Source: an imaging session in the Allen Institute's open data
# Inhibitory cells stay more active under vertical stripes, in a mouse that works and then runs

A vertical grating and a horizontal one might be expected to drive the inhibitory cells of the visual cortex about equally. In this patch of cortex they did not. Each flash produced a pulse of the same average size, but under vertical stripes the pulses rode on a raised floor of activity that lasted through the blank gaps. Among the inhibitory cells that showed a preference, those favouring vertical outnumbered the others by six or eight to one.

The mouse then supplied an experiment of its own. After 38 minutes it abruptly stopped working for water and began to run. The cells' orientation preferences survived this, as did their response to a change of stimulus. One finer property shifted later in the hour: the activity patterns that distinguished two versions of the vertical grating largely traded places, while those for the horizontal grating stayed fixed.

## The cells and the task

Cortical inhibitory neurons fall into a few families. From other work, parvalbumin (PV) cells track local excitation and inhibit cell bodies, somatostatin (SST) cells inhibit dendrites, and VIP cells mainly inhibit other inhibitory cells. Layer 1 has further types that receive long-range input. Here all families could express the calcium indicator jGCaMP8s, so any assignment of a cell to a family is a guess.

The recording follows 578 cells in the primary visual cortex of one five-month-old male mouse. They lay in eight planes, 400 µm wide and 49 to 341 µm deep, each imaged 9.5 times a second. Activity is given as the percentage change in fluorescence (ΔF/F), and differences as percentage points. The baseline slides with time, so levels far apart in the session are only roughly comparable.

The mouse was at an early stage of learning to report changes. A stationary grating appeared for a quarter of a second, every three quarters of a second, and repeated until it was replaced by one at right angles. Licking promptly after the change earned water, and licking too early postponed the change. There were four gratings: 0° and 180°, called vertical here, and 90° and 270°, called horizontal. These names follow the usual display convention, as the images themselves were not available. The two versions of each orientation presumably differ in where the bright and dark bars fall.

In the first 38 minutes, the working period, the mouse shuffled along at 2.5 cm/s on average and caught 57 of 67 changes. It was impulsive, and also licked at 32% of comparable unchanged flashes. In the remaining 23 minutes, the running period, it averaged 15 cm/s and caught 6 of 116. It had probably lost interest in water, since it left four of nine free drops untouched for about two minutes or longer. Without early licks to delay them, changes now came typically every 9 s instead of every 23 s. Figures for the running period leave out its few bouts of licking.

Repeated flashes excited 85% of the cells and suppressed 5%. Mean calcium began to rise within a tenth of a second and peaked at about 0.3 s. The surrounding mesh of inhibitory fibres pulsed too, and its stray light may inflate these responses. With that glow subtracted in full, 66% of cells were excited and 16% suppressed, and the pulses were less than half as large.

## Orientation sets the floor between flashes

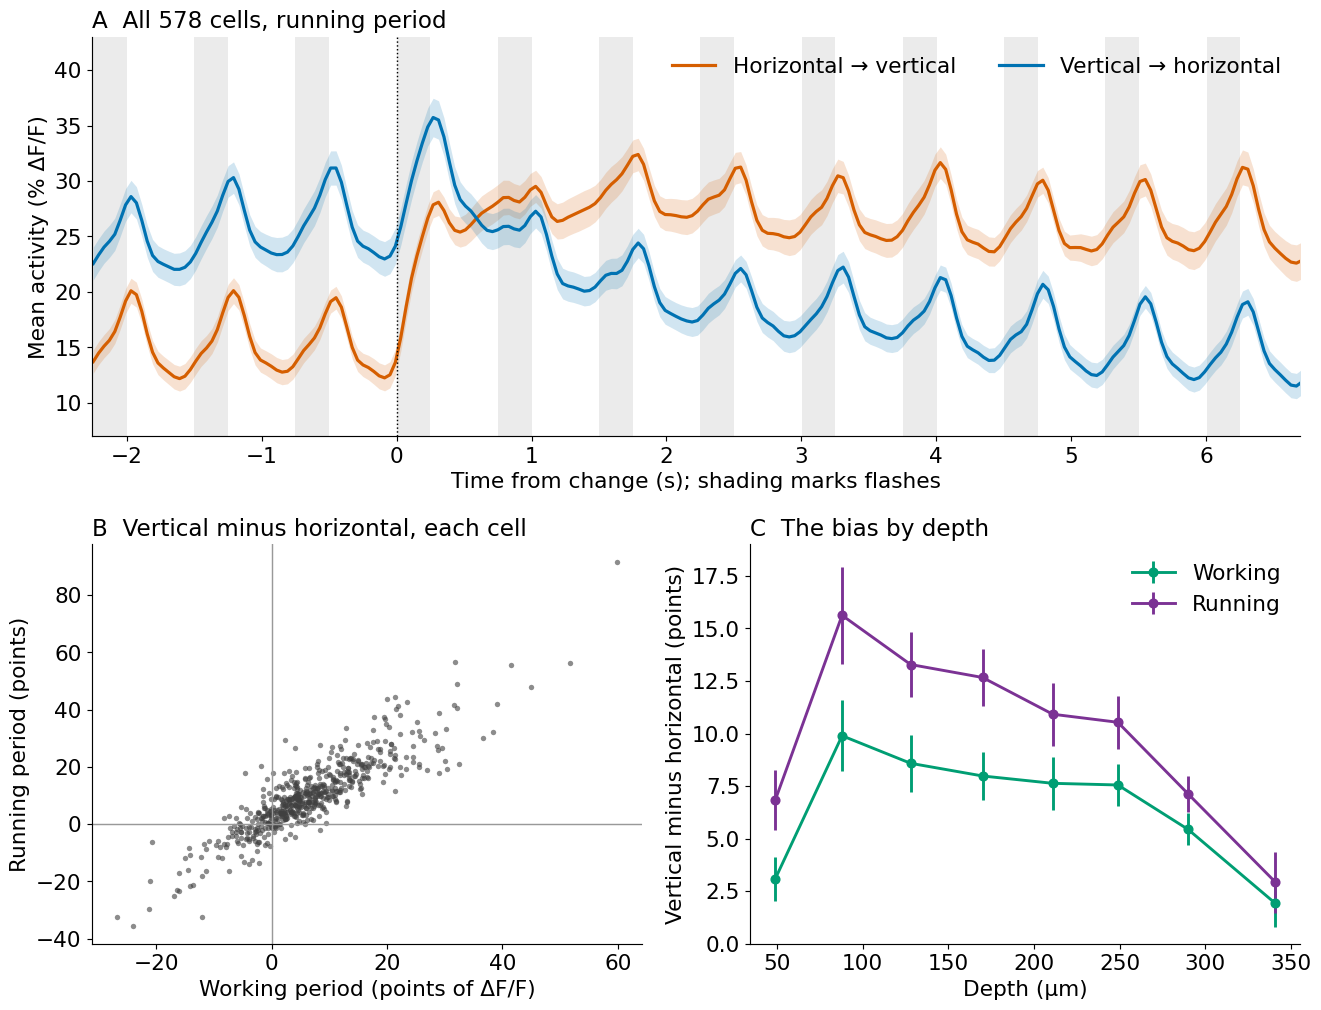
During running, activity in the blank gaps averaged 23% between vertical flashes and 13% between horizontal ones. The pulse on top of that floor was 5.9 points for vertical and 6.2 for horizontal (panel A). Judged by flash pulses alone, this population would have seemed to have no bias at all.

The floor was reliably higher under vertical stripes in 374 cells and under horizontal stripes in 45. During work the counts were 256 and 44, and the floors were 16% and 9.5%. Individual cells kept their bias across the two periods, with a rank correlation of 0.87 (panel B). The bias was largest at 88 µm, where it reached 16 points during running, and it dwindled to 3 points at 341 µm (panel C).

After a change, the floor moved to its new level over a few seconds, and in the working period the difference was still 8.6 points 15 to 30 s later. It was no longer reliable in the few longer runs of one grating. Activity in a single blank gap identified the orientation more than 99% of the time, in stretches of the session not used to learn the pattern.

Running and licking do not explain this. The mouse did about as much of each under both orientations. Allowing for speed, licks, rewards and slow drift left a bias of 6 points during work and 8 during running, larger than in any of 1,000 time-shifted comparisons. The surrounding fibres shared the bias, but stray light from them is an unlikely source: the cells that stood out most brightly from their background had twice the bias of the dimmest.

The raised floor need not mean that cells keep firing through the gap. The 100 most biased cells, picked during work and measured during running, sat at 41% under vertical and 15% under horizontal stripes, and relaxed with a time constant of 2.3 s. If calcium clears that slowly in these cells, it would smooth brief bursts into nearly the plateau observed. The firm result is that they are more active overall under vertical stripes.

VIP cells are plausible contributors. In other mice they prefer faint gratings moving from front to back, which have vertical bars, and many are suppressed by strong gratings (Millman and colleagues, 2020). The most biased cells here were more active still, at 56%, in the 20 s after the last flash of the session. My guess is that part of their preference is a release from suppression, with horizontal stripes holding them down harder than vertical ones. But the bias probably involves too many cells to belong to a single family.

## The two vertical gratings trade places

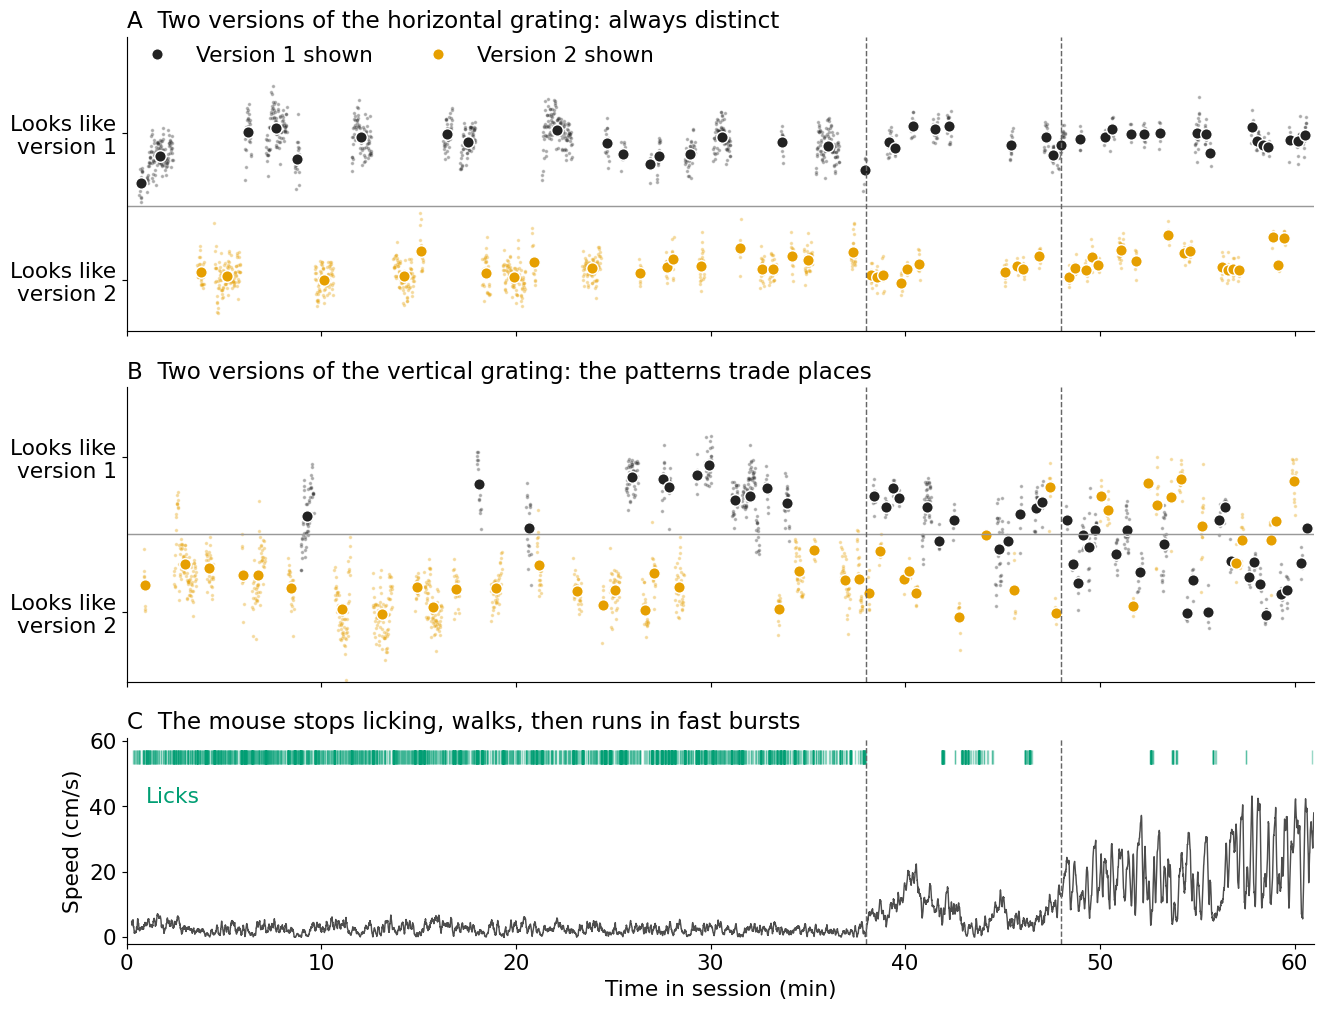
Inhibitory cells are often described as pooling their neighbours so broadly that they lose the details of an image. These cells distinguished two gratings of the same orientation. During work, their joint pattern identified which horizontal version was on the screen on essentially every flash, and which vertical version on 96%. In the figure, small dots are single flashes and large dots are runs of one grating, each placed according to the working-period pattern it resembles.

The horizontal patterns held for the whole hour (panel A). The vertical patterns did not (panel B). They still gave the right answer on 79% of flashes in the ten minutes after the mouse quit. From minute 48, when it began running in fast bursts, they gave the right answer on only about 30%, well below the 50% expected from guessing. In 27 of 37 late runs of a vertical grating, the cells' pattern was closer to the one earlier evoked by the other version. All 34 late horizontal runs were still identified correctly.

Single cells showed the same reversal. Of 62 cells that preferred one vertical version during work, 45 leaned the other way late in the session. Among 158 cells with a preference between the horizontal versions, only 20 did so. The upper four planes and the lower four reversed together. A drifting microscope or a fading indicator should have degraded both pairs, and the focus moved by no more than 3 µm.

The most economical explanation lies in the eye. Head-restrained mice move their eyes mainly horizontally, in steps of 10° to 20° (Meyer and colleagues, 2020). A sideways shift slides horizontal bars along their own length and changes nothing on the retina. The same shift can put a dark vertical bar where a bright one was. If the resting gaze moved by roughly one bar width, cells with perfectly stable receptive fields would appear to swap their preferences, and only for vertical stripes.

This remains an inference, because no eye recording was available. The reversal also followed time in the session more closely than momentary speed, so it would require a lasting shift of gaze or posture. The boundary at minute 48 was drawn after seeing the data, and the statistical support is moderate (p of about 0.02 for the reversal across cells).

Eye movements also offer a second account of the raised floor. Small sideways movements would keep refreshing a vertical pattern on the retina, while a horizontal pattern would keep falling on the same adapted inputs. This session cannot separate that from a built-in preference for vertical.

## Changes still register after the mouse quits

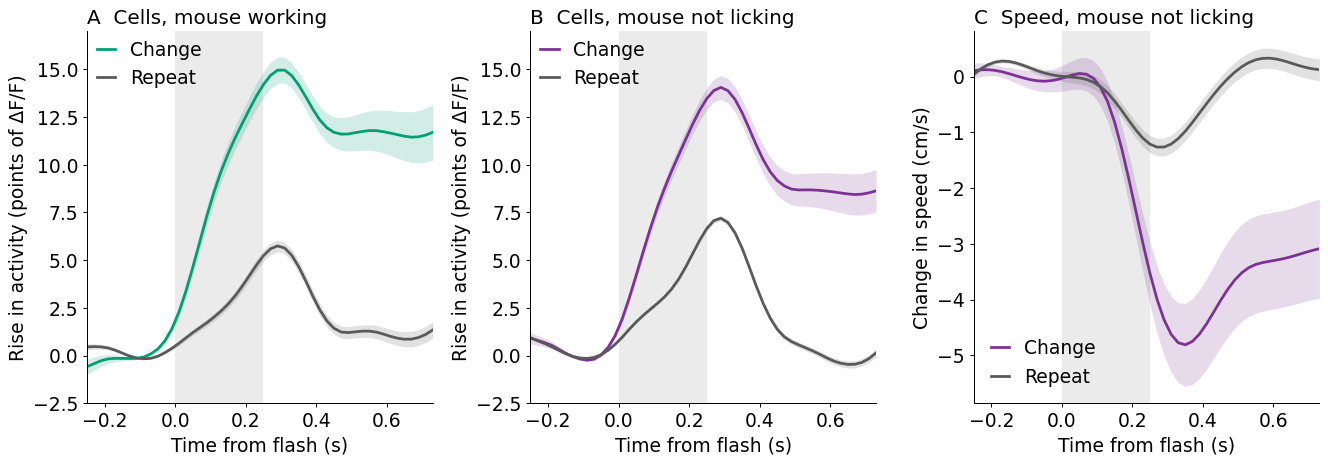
A change of orientation drove the inhibitory cells much harder than a repeat. During work, the population rose by 14.0 points at a change and 5.0 at a repeat. During running, with no licks or rewards nearby, it rose by 13.1 and 6.2. The change response was reliably the larger in 70% of cells during work and 65% during running, and the smaller in only about 1%.

It also lasted longer than the response to a repeat, which was gone by about half a second. During running, this tail came mostly from changes to vertical, which left the next gap 14 points higher, against 3 for changes to horizontal. The early response, however, is more than a step up to the preferred orientation. Changes to horizontal, which ultimately lowered the floor, first produced a rise of 11.7 points, against 6.2 for horizontal repeats.

The response said little about what the mouse would do. It measured 13.6 points on the 57 caught changes of the working period and 15.7 on the 10 missed ones. Nor had the running mouse stopped seeing the changes. It slowed by 4.8 cm/s about a third of a second after a change, against a brief dip of 1.4 cm/s after a repeat (panel C). Larger neural responses went with stronger braking, but the cells still rose by 11.4 points on changes with little or no braking.

The likely mechanism is adaptation of the inputs. Repetition weakens the excitatory cells and synapses tuned to the current grating, and a new orientation reaches fresh ones, which drive the inhibitory cells that pool them. A brief arousal signal may add to this. The task has no control that separates fresh input from true surprise. Whatever made the mouse quit, it left this sensory signal largely intact.

## Repetition sharpens the rhythm

Over the seconds after a change, overall activity fell, yet the pulse tied to each flash grew. During running it rose from 4.8 points on the third to fifth flashes to 6.4 on the ninth to twelfth. The same happened during work, from 2.7 to 4.4 points. Allowing for speed and licking left a growth of 1.6 points during running and 1.0 during work. In the running period the pulse grew reliably in 105 cells and shrank in one. The surrounding fibres shared the growth, and only 18 cells kept it reliably with that glow fully removed, so it is best read as a property of the local population.

During running, the peaks fell by 2.5 points and the troughs by 3.8; during work, only the troughs fell. The population thus passed from a smeared elevation after a change to a crisp beat locked to the screen. The sinking floor does not seem to cause the growth. The pulse grew by 2.3 points in the quarter of cells whose floor fell furthest, and by 1.9 in the quarter whose floor held steady. In other work, PV and VIP cells respond more and more strongly over seconds of stimulation (Heintz and colleagues, 2022). A similar sensitisation may operate here, or the circuit may simply be recovering from the burst set off by the change.

Longer histories mattered little. Changes that ended a longer run of repeats evoked slightly more activity across the flash and the following gap (rank correlation 0.23). Within neither period did the change response decline with time.

## The first steps matter more than a sprint

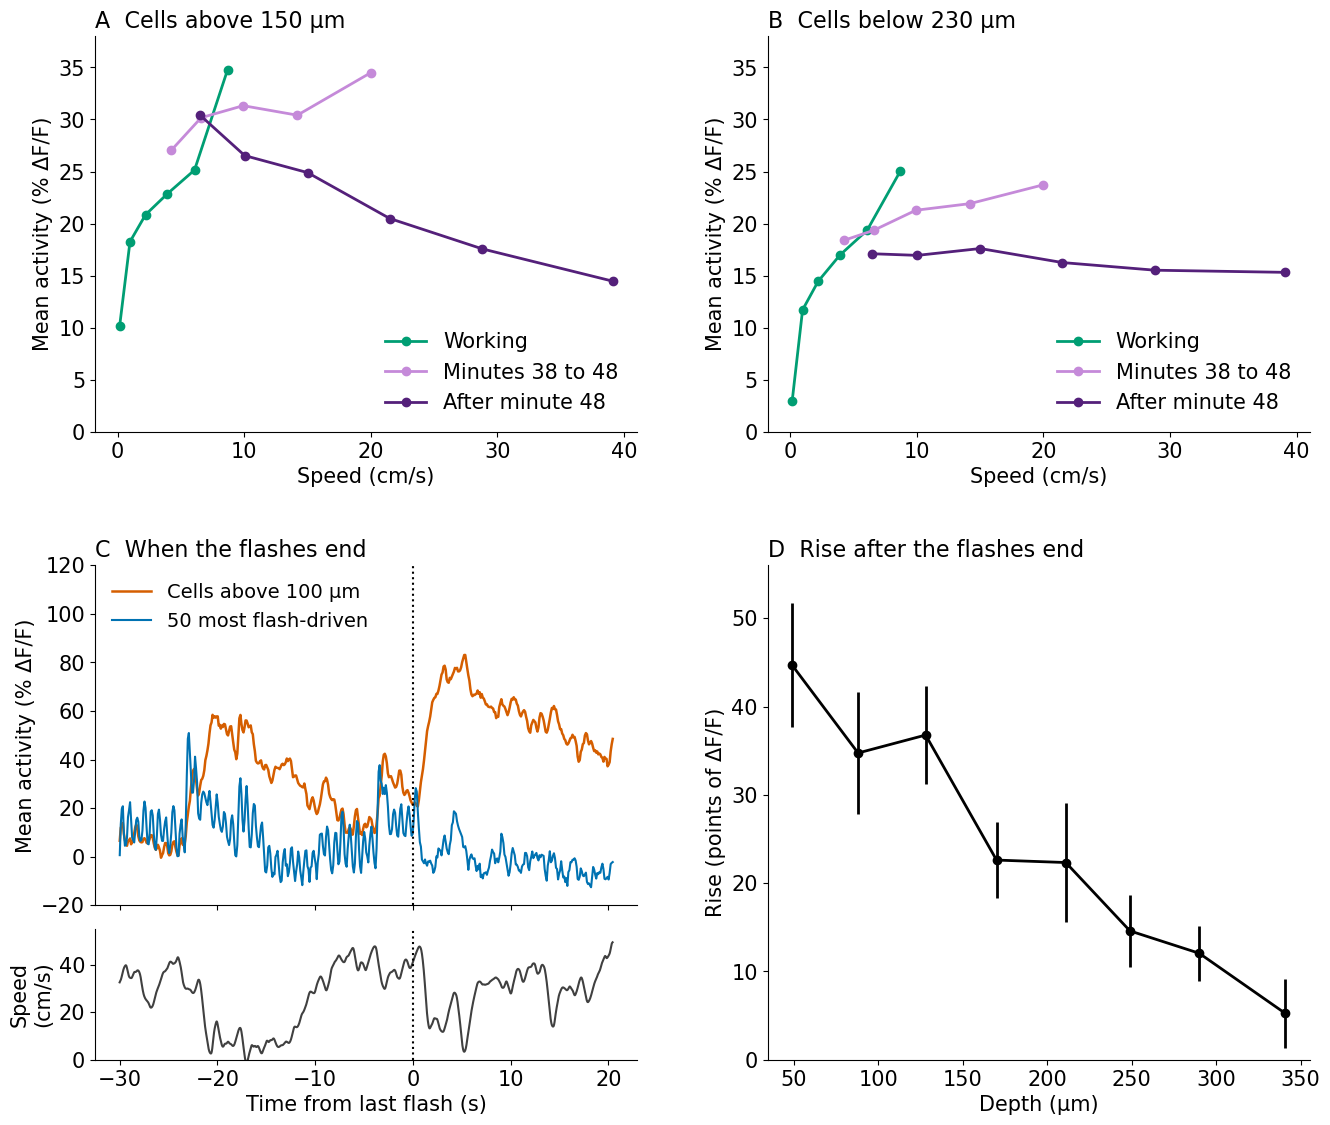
During work, even slight movement lifted almost the whole population. Activity rose with speed in 542 of the 578 cells and fell in 4. The mean was 7% when the mouse was still and 23% when it moved faster than 5 cm/s.

When the mouse quit, mean activity went from 12% over the preceding five minutes to 29% over the next three or so, and 86% of cells rose. It dropped to 6% during a short return to slow movement and licking around minute 43, which rules out simple drift. Speed is not the whole explanation either. At walking speeds of 3 to 8 cm/s, activity was 17% in the five minutes before the mouse quit and 32% in the five minutes after, so a change of internal state probably contributed.

Faster running added little. In the first ten minutes after quitting, cells above 150 µm stayed near 30 to 35% at speeds from 7 to 20 cm/s (panel A). In the final 13 minutes, when the mouse alternated sprints with abrupt slowing, they were less active the faster it ran, falling from 30% at a walk to about half that at 40 cm/s (correlation −0.38, allowing for stimulus and time). Cells below 230 µm were nearly indifferent to speed over the same stretch (−0.07; panel B). Across all depths, 276 cells now fell with speed and 96 rose.

Locomotion is known to raise the activity of VIP, SST and PV cells during visual stimulation (Pakan and colleagues, 2016). The steep rise at low speed agrees with that and suggests a change of state that saturates early. The late decline at high speed is less expected. One guess is that superficial cells follow alerting events, which interrupt a sprint, more than they follow the legs. Without a pupil measurement, arousal and movement cannot be separated.

## Superficial cells surge when the flashes stop

The pulse evoked by a flash grew with depth, from 3.3 points at 49 µm to 7.2 at 290 and 341 µm. The end of the stimulus sequence revealed the opposite gradient. Over the final 20 s without gratings, 73% of cells were more active than in the preceding two minutes. The rise was about 45 points at 49 µm and only 5 at 341 µm (panel D). Meanwhile the 50 most strongly flash-driven cells fell, on average, to baseline (panel C).

This was a single event, and it came only four seconds after a change to vertical. The mouse also braked as the flashes ended, from 38 to 17 cm/s, and slowing by itself went with a rise in superficial cells, as it did about 20 s earlier in panel C. But the surge outlasted the braking. Once the mouse was sprinting again, cells above 100 µm averaged 53%, against 19% during sprints under vertical flashes. The 20 s before the very first flash also gave a similar ranking of cells (rank correlation 0.61), although the mouse was then in a quite different state.

The pattern suggests two opposed groups. Strongly flash-driven cells, perhaps SST and PV cells, follow the stimulus. A more superficial group, perhaps VIP and layer 1 cells, may be held down while the stimulus keeps returning, or roused by its disappearance. In mice trained on this task with familiar photographs, VIP cells are suppressed by each image and ramp up when one is omitted (Garrett and colleagues, 2020). A related release may already be present at the grating stage of training, although one session cannot say whether learning produced it.

## What this circuit appears to do

In this mouse, the inhibitory population carried a fast pulse for each flash, a larger and longer one for each change, and a slow level that varied with orientation, movement, behavioural state and the presence of the stimulus. The change response and the orientation bias were present whether or not the animal was trying to earn water. The slow level varied by more than the size of a repeated flash's pulse, so each flash met a differently prepared circuit. Because some of these cells inhibit other inhibitory cells, and excitatory cells were not recorded, a higher floor need not mean a quieter cortex.

